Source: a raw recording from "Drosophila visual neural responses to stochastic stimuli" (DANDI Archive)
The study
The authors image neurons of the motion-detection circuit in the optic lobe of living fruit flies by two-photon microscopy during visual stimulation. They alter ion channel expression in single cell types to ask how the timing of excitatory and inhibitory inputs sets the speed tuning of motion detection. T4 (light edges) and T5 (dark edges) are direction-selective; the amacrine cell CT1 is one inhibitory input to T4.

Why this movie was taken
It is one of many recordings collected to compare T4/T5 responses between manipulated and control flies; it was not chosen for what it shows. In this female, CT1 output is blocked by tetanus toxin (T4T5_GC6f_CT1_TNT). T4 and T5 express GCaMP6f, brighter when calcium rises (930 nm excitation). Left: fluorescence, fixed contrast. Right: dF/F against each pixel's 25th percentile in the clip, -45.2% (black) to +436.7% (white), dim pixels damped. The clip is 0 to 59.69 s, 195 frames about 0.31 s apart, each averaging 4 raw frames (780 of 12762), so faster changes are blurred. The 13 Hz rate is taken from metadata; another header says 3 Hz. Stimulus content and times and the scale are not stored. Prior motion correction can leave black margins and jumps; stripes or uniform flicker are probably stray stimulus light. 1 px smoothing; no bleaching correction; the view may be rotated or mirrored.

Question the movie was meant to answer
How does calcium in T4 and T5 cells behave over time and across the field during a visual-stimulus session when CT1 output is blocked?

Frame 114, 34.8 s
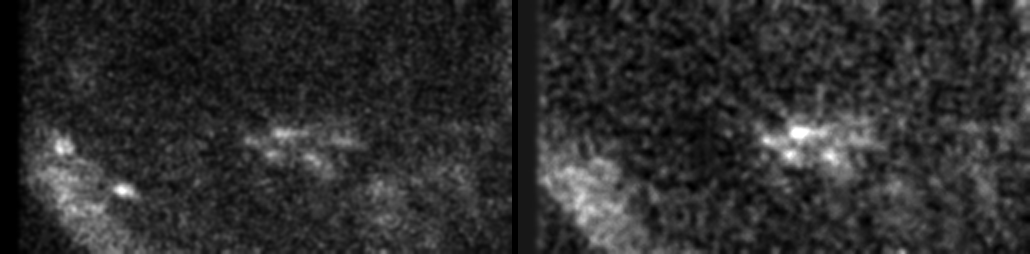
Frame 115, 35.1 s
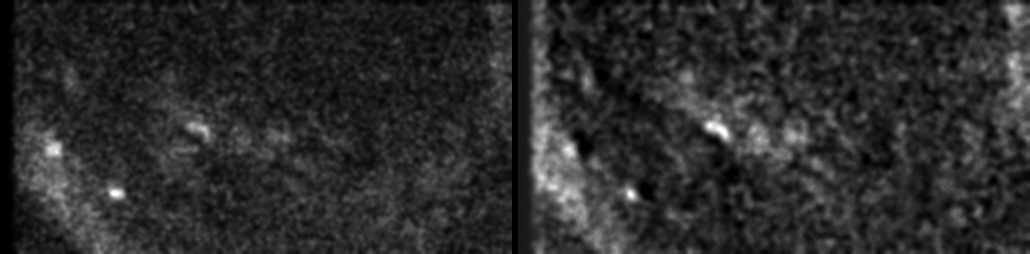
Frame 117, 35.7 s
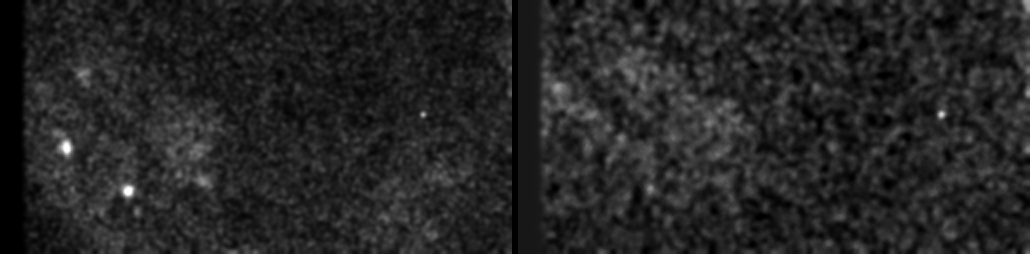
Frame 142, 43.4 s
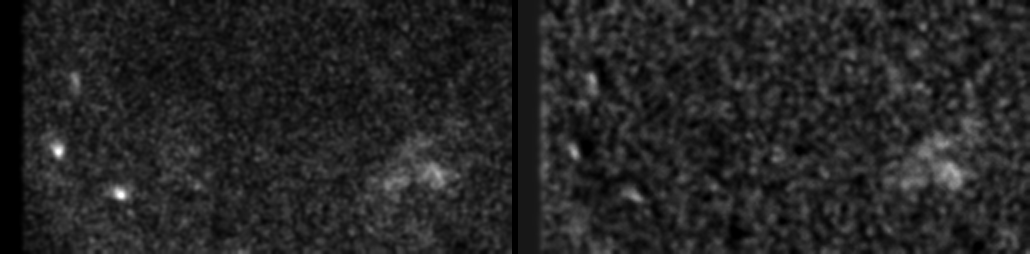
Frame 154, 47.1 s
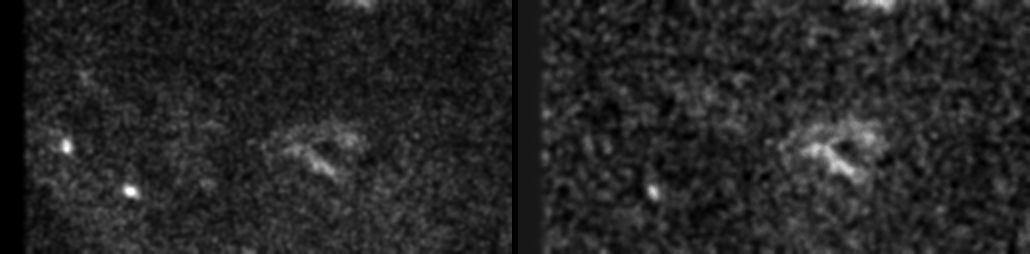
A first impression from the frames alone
Slow outward response of T4/T5 processes with no matching change in stray light. Seen: from about 41.5 s calcium builds over roughly 1.3 s in an arched, lobed patch, then passes to the far cluster by 43.4 s. It runs in the first bout's direction but more slowly, and the middle of the route and the edge band stay near rest. The stray light does not step, and the notes report three controls largely quiet in these seconds while two other CT1-blocked flies also respond away from the shared times. Established: CT1 normally gives GABA-mediated inhibition to T4 and T5. Inference: weak or internally generated excitation might reach threshold once this inhibition is lost, and its orderly spread would mean something still drives neighbouring columns in turn. Alternatives are a slow or low-contrast stimulus covering only part of the map, or head or body movement of this fly.

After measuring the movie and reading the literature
Brief neuron flare as the brain shifted
Once in this one-minute clip, while the background light held steady, a small patch of motion-detecting neurons lit up and then its neighbour did, at about the moment the fly's brain made its largest shift of the minute; whether the shift, the blocked inhibitory cell or an unseen stimulus caused it is untested.

First, what failed. A movement-triggered test across all six flies does not establish movement as the cause: 9 of 28 off-edge brain displacements have nearby activity, counting the event itself; in the five other flies it is 8 of 26 against about 4.4 expected by chance, and no fly with repeated displacements is individually significant. Nor does this fly show the raised event rate that disinhibition predicts. The cause remains untested.

What is seen is solid but single: one event in one CT1-blocked fly. Near 41.5 s a lobed patch of T4/T5 processes began to brighten, peaked at 42.8 s (dF/F 1.1) and handed over to a neighbouring cluster (0.41) that stayed up until 44.0 s, while mid-route and first knot remained near rest. The hand-over took 0.9 s, against 0.2-0.4 s in three edge responses, so 'slower' holds for this event. The patch largely overlaps cells that answered the first light edge.

Background in six flies follows one timeline, with light edges near 12 and 34 s and dark edges near 24 and 47 s; the event lies in a bright plateau and three controls are silent then. A small bump in this fly's dim background is probably scattered glow from the patch. Background mixes light and calcium, so an unlogged local stimulus is not excluded.

The first reader overlooked that the brain made its largest displacement of the minute at 42.2-43.1 s, hidden as a wider black margin by prior motion correction. Focus change is unlikely: bright spots and rest of field are unchanged, and a similar but smaller shift at 51 s brightened nothing. But calcium may lead displacement by one frame, and four-frame averaging makes that order unsafe. Visual reafference is my leading candidate at only about 35%, resting on one coincidence (chance about 6%) and on the known excitation of fly tangential cells by retinal saccades (PMC10103069).

The disinhibition idea keeps some life at dataset level: 13 and 5 off-edge events in the two other CT1-blocked flies against one in each of three controls. But three flies against three, in different planes, without a toxin-inactive control, cannot assign cause, and this fly has only one event.

The clip is 6% of the recording, so a repeated stimulus response could look like a lone event, and times rest on an assumed 13 Hz. The stimulus log, eye tracking and darkness would decide. The source paper could not be opened; the record mentions nothing like this.

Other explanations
1. CT1 block lets weak or internal excitation reach threshold: about 25%. For: 13 and 5 off-edge events in the other two CT1-TNT flies against 1, 1, 1 in controls; 991's mostly without large movement (8 of 13). Against: this fly has 1 event, like each control; 3 against 3 flies in different planes; two controls are slo-RNAi without driver, only one carries the CT1 driver; no toxin-inactive control.
2. A local, slow or low-contrast stimulus over these cells: about 20%. For: orderly spread, lag longer than at edges, same processes as edge responses; the stimulus is unlogged. Against: three controls on the same timeline are silent at 41.5-44.6 s, but their planes may view other parts of space.
3. A joint motor or state signal causing both movement and firing: about 15%. For: calcium leads by up to 0.3 s. Against: very local response.
4. Focus shift, registration or other processing artefact: about 5%. Against: bright spots keep intensity (314.8k vs 309.8k, SD 10.2k), rest-of-field similarity is unchanged (0.912-0.931 vs 0.914), the same-direction shift at 51 s brightens nothing, and the far cluster outlasts the shift. Not excluded: a small axial movement adding to the near patch, since no static structure lies beside it.
Could processing make it? Averaging 4 raw frames could blur the onset order and hide faster steps, so the calcium lead over movement is unsafe; it cannot create a 0.9 s hand-over. Motion correction hid the movement in the margin. The 60 s excerpt (6% of the recording) could make a routine or repeated stimulus response look like a lone event. The frame rate is assumed: at the 3 Hz in the other header, all times stretch about fourfold.

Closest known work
NEAREST OPENED: PMC10103069 (passages read): spontaneous retinal saccades drive direction-selective responses in HS/VS cells viewing a stationary grating. Same: motion-pathway activity with the fly's own movement. Differs: tangential cells by patch clamp with the retina tracked; here T4/T5 calcium, brain displacement only, CT1 blocked. Left as new: at most one T4/T5 example coinciding with brain displacement, cause untested.
PMC13211874 (passages read): blocking C2/C3 raises T4/T5 flash responses and lowers direction selectivity. Differs: other cells, evoked responses.
PMC8371135 (passages read): CT1 among ON inputs to T5; no CT1-block events in the passages read.
PMC9651947 (search listing only, not opened): self-motion signals modulate visual projection neurons.

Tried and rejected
Duplicate frames: none. Focus or registration artefact: unlikely, tests in a check. Stray-light step: none; small bump reported. Early arrival of the shared dark edge: unlikely, since that edge runs leftward and later, the event rightward (kymograph). Movement as a general trigger across flies: tested and not established. Raised off-edge rate in this fly: tested and not found. My earlier claim that fly 580's bursts are tied to movement is withdrawn: its displacements are frequent and the match is not significant (3 of 8, p 0.31). My earlier 11% activity in control 394 was mostly edge artefact (0.8% with the stricter detector). Movement in 450 is unmeasurable in 8 frames (registration failure).

